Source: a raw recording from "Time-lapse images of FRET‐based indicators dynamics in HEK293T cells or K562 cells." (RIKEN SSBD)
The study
Clustered protocadherins are cell-surface adhesion proteins involved in neuronal self-recognition. FRET indicators of their binding between cells were tested in live human HEK293T cells. One population expresses mouse protocadherin γB2 with the donor mTurquoise2 in extracellular domain EC1; the other expresses γB2 with the acceptor Venus in EC5. Both lack the intracellular domain. The populations were mixed and imaged 24 h later.

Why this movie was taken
It is one of a set of one-minute close-ups of single donor-acceptor contacts, made to compare original with optimized linkers and matched with mismatched protocadherin pairs. This is a matched γB2 pair with original linkers. Top, cyan: donor (405 nm excitation). Bottom, yellow: acceptor excited directly at 515 nm, not a FRET channel. Both panels show the same 27.6 x 7.2 µm field, one confocal plane, 60 frames about 1.05 s apart (0 to 62.0 s). Between frames 10 (9.5 s) and 11 (10.6 s), a brief 515 nm pulse was aimed at an undrawn circle 2.8 µm wide, about 75% from the left and 65% from the top of each panel, to bleach Venus. The pulse itself is not shown. Images are lightly smoothed and enlarged, with fixed contrast per channel and no drift or fading correction.

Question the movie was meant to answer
Does donor brightness in the targeted part of the contact change after the acceptor is bleached, as a test for FRET there?

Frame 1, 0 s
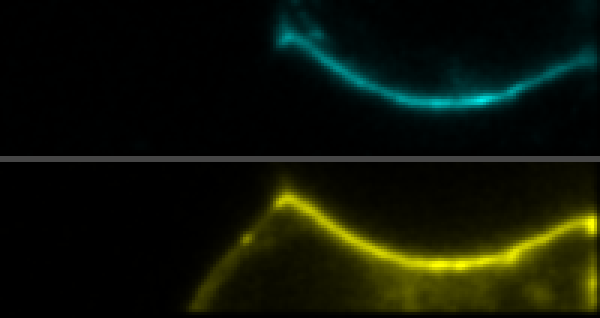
Two HEK293T cells meet here along a curved junction held by matched protocadherin γB2. The upper cell carries γB2 with mTurquoise2 in EC1, and it bulges into the lower cell, which carries γB2 with Venus in EC5. Structural work on clustered protocadherins shows that partners bind antiparallel through EC1-EC4, so EC1 of one molecule lies beside EC4 of the other. This should bring the donor close enough to Venus for FRET, which would dim mTurquoise2. Bleaching Venus should then brighten the donor locally if transfer is occurring.

Before the pulse, the junction is already established: mTurquoise2 and Venus trace the same arc and both end at the corner where the cells part. Venus is much brighter along this arc than on the acceptor cell's free edge. Only one of the two apposed membranes carries Venus, so this is not simple doubling of membrane; γB2 has probably been trapped there by trans binding, perhaps with cis clustering. Brighter stretches near the bottom of the arc, within the future target, suggest uneven packing or membrane folding. Diffuse Venus inside the acceptor cell is probably γB2 in secretory or endocytic compartments. Overlap shows shared location only at optical resolution; it does not yet show FRET.

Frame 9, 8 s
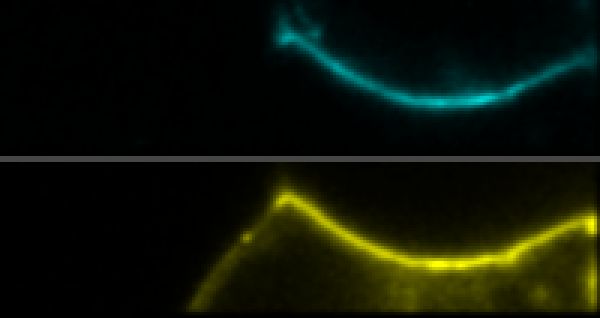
The junction holds steady through this pre-bleach baseline. The two cells stay apposed along the same arc, and γB2 keeps its distribution on both sides: Venus remains enriched at the contact over the free edge, with its brightest stretches at the bottom of the arc in the same places. Those stretches are therefore stable structures over seconds, as expected for γB2 held by trans binding or for a fixed membrane fold. A steady pattern does not mean the molecules are immobile, since exchange among equally labelled proteins would be invisible; bleaching Venus can expose it.

The mTurquoise2-rich patch on the donor membrane, which lies nearer the edge of the target than its centre, brightens and dims between neighbouring frames and looks weaker at 8 s. That is probably detection noise or slight membrane movement rather than a change in binding. A donor rise after the pulse must exceed this flicker and be confined to the target to support FRET.

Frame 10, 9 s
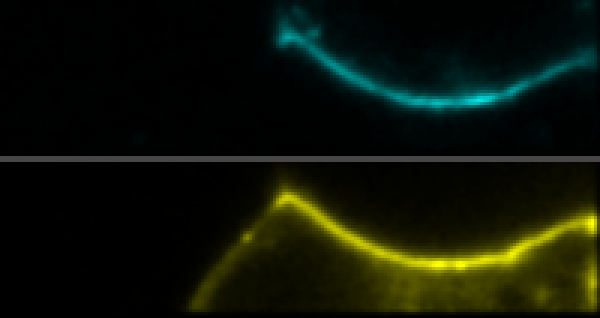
The junction has not visibly changed: the two cells stay apposed along the same arc, and γB2 remains concentrated there on the acceptor side, with Venus still brightest in the same short stretches at the bottom of the arc. This is still the intact state before bleaching, so any energy transfer should still be dimming mTurquoise2 here.

The mTurquoise2-rich patch near the target's edge has brightened again after looking weaker a second earlier. Because Venus has not yet been bleached, acceptor loss cannot explain that rise. Its quick reversal fits detection noise or slight membrane movement in and out of the focal plane better than γB2 unbinding and rebinding. A single brighter donor frame after the pulse would therefore be weak evidence for FRET; a convincing rise would persist across frames, coincide with Venus loss and be missing from the untargeted contact.

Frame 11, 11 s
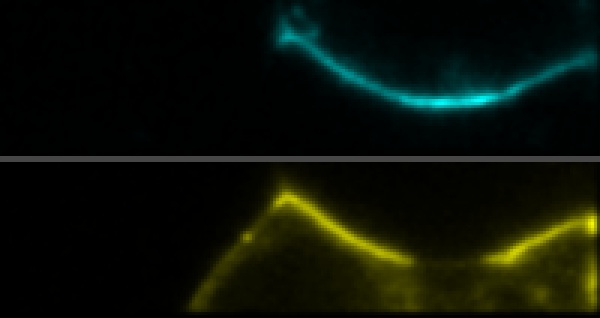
The 515 nm pulse has destroyed Venus fluorescence across the target but left the junction itself intact. γB2-Venus loses about 85% of its signal at the bottom of the arc, including the two brightest stretches, while mTurquoise2 still traces an unbroken contact, so the cells have not separated. Venus inside the acceptor cell just beneath drops to about half, as expected because the beam passes through cytoplasm as well as membrane. The gap's fairly sharp ends show that γB2 from the flanks has not refilled it within about a second.

mTurquoise2 now brightens by about a quarter along the bottom of the arc, including the target's centre, against a baseline flicker of 1-3%; the arms change by only 1-4%. This matches the prediction: donors that had been passing energy to Venus on trans-bound partners now emit it themselves. A cyan-emitting product of bleached Venus is an unlikely main cause, because the acceptor cell's interior also lost Venus yet gained only about a tenth of the donor-channel signal such a product would predict. Direct brightening of the donor by the pulse remains possible; 10-15% was reported for CFP and Cerulean (PMC3072413). One frame is not decisive; the rise must persist.

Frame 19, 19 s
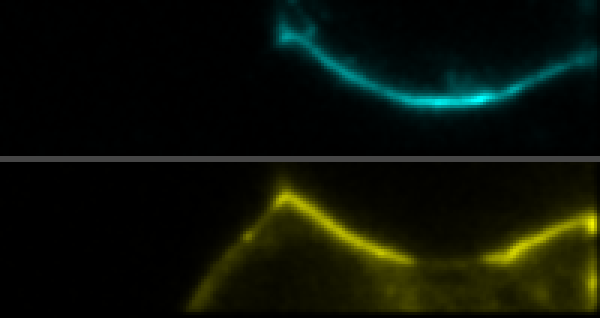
ΓB2 in the contact is barely exchanging, while part of the acceptor cell's internal pool is mixing. Eight seconds after the first post-bleach image, the Venus gap in the junction is still dark, with ends almost as sharp and in the same places, so few unbleached molecules have moved in from the flanks. These constructs lack the intracellular domain, so anchoring through that tail cannot explain the hold. Trans binding with cis assembly is more likely: the related γB4, when it lacks the same domain, forms an ordered zigzag array between HEK293 cells (PMC11830823). Just beneath, the darkened interior has regained some signal, rising from about 51% to 60% of its starting level, as expected if γB2-Venus moves through ER or vesicles. The brighter patch beside it has hardly changed.

mTurquoise2 stays about a quarter above baseline along the bottom of the arc in every frame, despite small fluctuations, while the arms show no matching rise. The increase therefore outlasts the earlier flicker, strengthening the case for FRET. A lasting direct effect of the pulse on the donor would also persist, so persistence alone does not exclude it.

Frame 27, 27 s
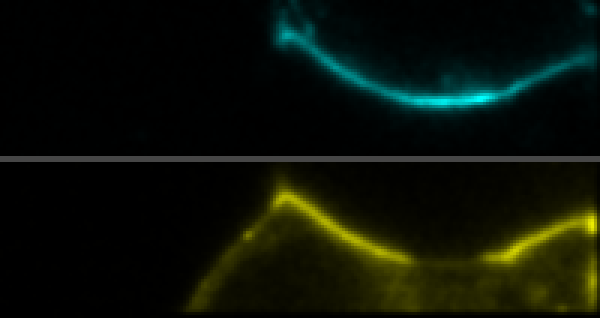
The junction remains locked while the acceptor cell's internal γB2 mixes only slowly. About 17 s after the pulse, the Venus gap has kept its width and fairly sharp ends. The faint line spanning it was already there just after the pulse and gained only about 2% of the original contact signal in the first seconds, so it is mostly residual Venus. A membrane protein diffusing freely at a typical 0.1 µm²/s would spread nearly 2 µm in this time, enough to blur the 2.8 µm target badly. Contact γB2 must move far more slowly, probably because trans and cis bonds make each molecule part of a larger assembly. Just beneath, internal Venus is more even than just after the pulse but has changed little since 19 s and remains below its neighbours. This pool is a different compartment, so it is not a control for free membrane.

mTurquoise2 stays bright along the bottom of the arc, its two brightest stretches varying only slightly. That fits the held gap: with few fluorescent acceptors arriving, donors should stay unquenched. This adds consistency rather than proof of FRET.

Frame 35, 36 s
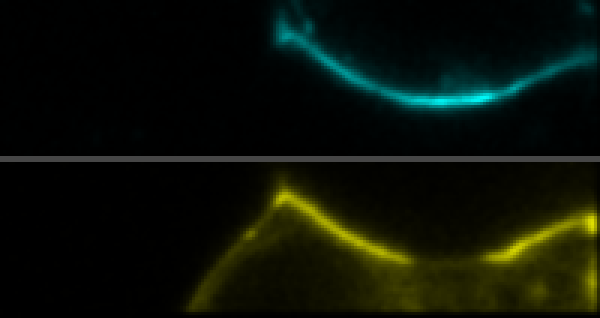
The junction stays locked, and γB2 on the acceptor side still shows no measurable exchange about 26 s after the pulse. The Venus gap keeps its width and both ends. The faint line that spanned it at 27 s has not strengthened and is, if anything, harder to see, which argues against slow entry and for residual Venus or noise. Blurring of the ends by less than about half a micrometre would put lateral diffusion roughly below 0.01 µm²/s, consistent with γB2 held in a large trans- and probably cis-bonded assembly. The internal Venus pool lies just beneath, yet has not visibly refilled the contact, so secretion probably adds little on this timescale.

mTurquoise2 stays bright along the bottom of the arc, with only flicker between its two brightest stretches. This sustained signal fits continued loss of acceptors, but does not show that the donors are immobile: a donor arriving from the flanks would also be unquenched here.

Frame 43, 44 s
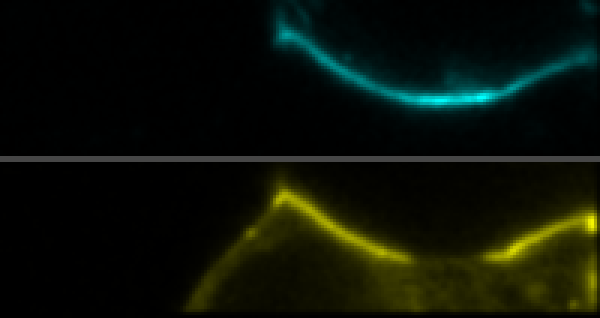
The acceptor side of the junction shows no exchange over these eight seconds, so γB2 there remains locked in place about 34 s after the pulse. Exchange would work both ways, yet the Venus gap has not filled, and the flanks bordering it fade no faster than the distant arms, as imaging alone would cause. Bleached γB2 is therefore not measurably spreading out either. The corner where the cells part has stayed put, while the bottom and far arm of the contact creep about 0.05 µm toward the donor cell, continuing a slow bending.

The acceptor cell is still active inside. A small Venus-bearing spot appears at about 42 s and runs straight away from the contact at about 0.7 µm/s, reaching the border of the imaged field at 44 s. That speed and direction suggest a vesicle carried by a motor along a microtubule, and its path leads away from the junction rather than delivering γB2 to the gap. A larger rounded body stays nearly in place.

mTurquoise2 stays bright along the bottom of the arc, varying only within its flicker. Donors therefore show no sign of renewed quenching, which fits continued acceptor loss.

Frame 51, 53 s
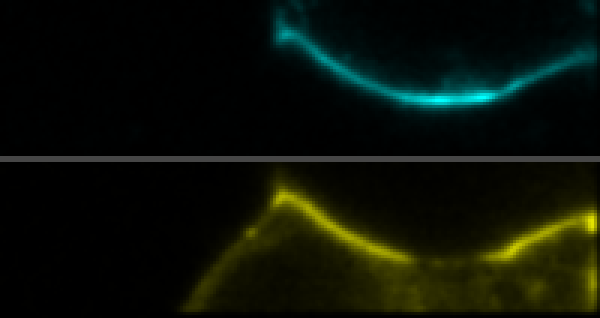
ΓB2 in the acceptor cell's contact membrane remains locked in place about 42 s after the pulse, while the contact as a whole bends slightly. The Venus gap keeps its width and both ends; a faint, patchy trace across it is no stronger than earlier flicker, so it does not establish recovery. The gap's ends have blurred by at most about 0.1 µm since the pulse, which puts lateral diffusion near 0.001 µm²/s or below, about a hundredfold slower than a freely diffusing membrane protein.

The acceptor cell's free edge moves outward by only about 0.03 µm in this interval, and the corner holds. The bottom of the contact and its far arm continue their slow creep toward the donor cell, so the cells can change shape without peeling the bonded zone. The small cytoplasmic spot is gone a second after 44 s; it was already running toward the border of the imaged field, so it probably left it.

mTurquoise2 stays bright along the bottom of the arc. The hazy donor pool just inside that membrane keeps the same strength, and no delivery to the contact is resolved.

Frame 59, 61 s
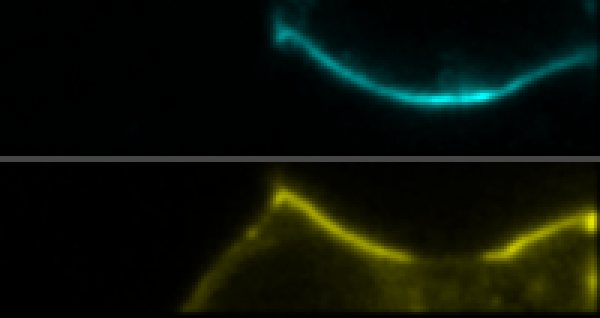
ΓB2 stays locked in the acceptor cell's contact membrane to the end of the record, about 51 s after the pulse. The Venus gap keeps its width, about 3.7 µm at half depth, and both ends, and the faint trace seen across it at 53 s has faded, so it was not the start of recovery. This favours a bonded assembly, although free plasma membrane was never bleached for comparison. The hold is within the membrane only: since the start, the bottom of the contact has bent about 0.15 µm and its far arm about 0.2 µm toward the donor cell, while the corner stayed put and the pattern travelled with the membrane.

mTurquoise2 is still about a quarter above its baseline along some 3 µm inside the Venus gap, with only flicker within it. Donor brightness therefore rose when the acceptor was lost and stayed high while the acceptor stayed absent, as expected if trans-bound γB2 had been transferring energy there. Direct brightening of the donor by the pulse could be excluded by bleaching a donor-only contact; a mismatched pair would test dependence on binding.

The donor cell's hazy pool persists just inside the contact, probably as mobile intracellular γB2.

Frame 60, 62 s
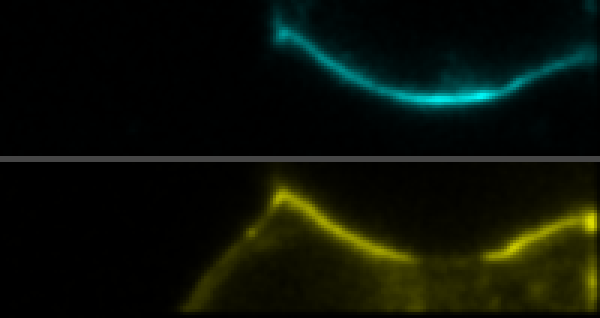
The junction did not visibly change in this last second. γB2-Venus is still missing from the same stretch of contact about 52 s after the pulse, and the flanks still end where they did, so neither sideways exchange nor delivery has measurably restored it. mTurquoise2 stays bright opposite that gap, its two brightest stretches evening out only within their usual flicker.

In the acceptor cell, a brighter Venus-bearing region remains beneath one end of the gap, with a fairly distinct edge toward the darker cytoplasm under the bleached contact. A bright streak with an edge close to this place was present before the pulse, with a similar contrast to its neighbour, so this is mainly a lasting local cluster of ER or vesicles rather than a mark left by bleaching. The cytoplasm under the target is still somewhat darker relative to its start than its neighbours, so some internal γB2 has not mixed.

The record answers its question with a yes: donor brightness rose by about a quarter where acceptor was lost and stayed up. FRET between trans-bound γB2 molecules is the likeliest cause, though a control for direct donor brightening by the pulse is still missing.

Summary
Two HEK293T cells are held together by protocadherin γB2: the donor cell displays mTurquoise2 in EC1, the acceptor cell Venus in EC5. Antiparallel trans binding, known from structural work, should bring donor and acceptor close enough for FRET, which dims mTurquoise2. From 0 to 9.5 s the junction was steady, with both proteins along one arc and Venus far richer there than on the acceptor cell's free edge. The pulse between 9.5 and 10.6 s removed about 85% of the Venus signal at the target, leaving a gap about 3.7 µm wide at half depth, without parting the cells. mTurquoise2 brightened by about a quarter along some 3 µm in the first frame afterwards and stayed up to 62 s. The Venus gap kept its width and fairly sharp ends, so γB2 on the acceptor side scarcely exchanged over about 52 s (lateral diffusion of the order of 0.001 µm²/s or less), probably because trans and cis bonds hold it in an assembly. Meanwhile the acceptor cell's internal Venus partly redistributed, its free edge moved outward by only about 0.1 µm, and the bottom and far arm of the contact crept 0.15-0.25 µm toward the donor cell while the corner held; a small focus change could contribute.

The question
Yes: donor brightness rises by about 26% in the targeted contact after acceptor bleaching, against a baseline flicker of 1-3%. The 9 s and 11 s frames show it best: Venus disappears and mTurquoise2 brightens opposite the gap, while the untargeted arms change by only 1-4%. Frames at 27, 53 and 62 s show that the gain persists. Taken as FRET, it means an apparent efficiency of about 0.2 in this one contact, uncorrected for residual Venus. Two other contacts with the same original linkers rose by about 17% and 20%. FRET between trans-bound γB2 is likeliest. A cyan-emitting Venus photoproduct is an unlikely main cause, because bleached Venus inside the acceptor cell gave about a tenth of the expected donor-channel signal. Direct brightening of the donor by the pulse, reported at 10-15% for CFP and Cerulean (PMC3072413), is untested here and could supply part of the rise. Linker and matching effects need comparison across the companion movies.

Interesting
1. Contact γB2 barely exchanges despite lacking its intracellular domain. Extracellular bonds may suffice to hold it: γB4 without that domain forms ordered zigzag arrays between HEK293 cells, whereas full-length γB4 does not (PMC11830823). I am confident of the missing recovery, moderately of the cause. Bleach free membrane in the same cell, and compare full-length γB2 and trans- and cis-interface mutants over several minutes.

2. The acceptor cell's internal Venus refills only in part, mostly within about 10 s of the pulse, and a brighter region beneath one gap end, already present before the pulse, persists to 62 s. It is probably clustered ER or vesicles. A separate small spot ran away from the contact at about 0.7 µm/s at 42-44 s, as a motor-driven vesicle would. Compartment identity is unknown. Image ER and endosome markers in z-stacks.

3. Fine donor-bearing structures beside the contact corner change shape, and a short spur shrinks away between 0 and about 44 s, while the corner itself shifts only slightly. They lie on the inner side of the donor cell's free edge, so membrane folds or tubules seem likelier than free filopodia. Confidence is low in one plane. Label actin, image in three dimensions, and inhibit Arp2/3 or formins.

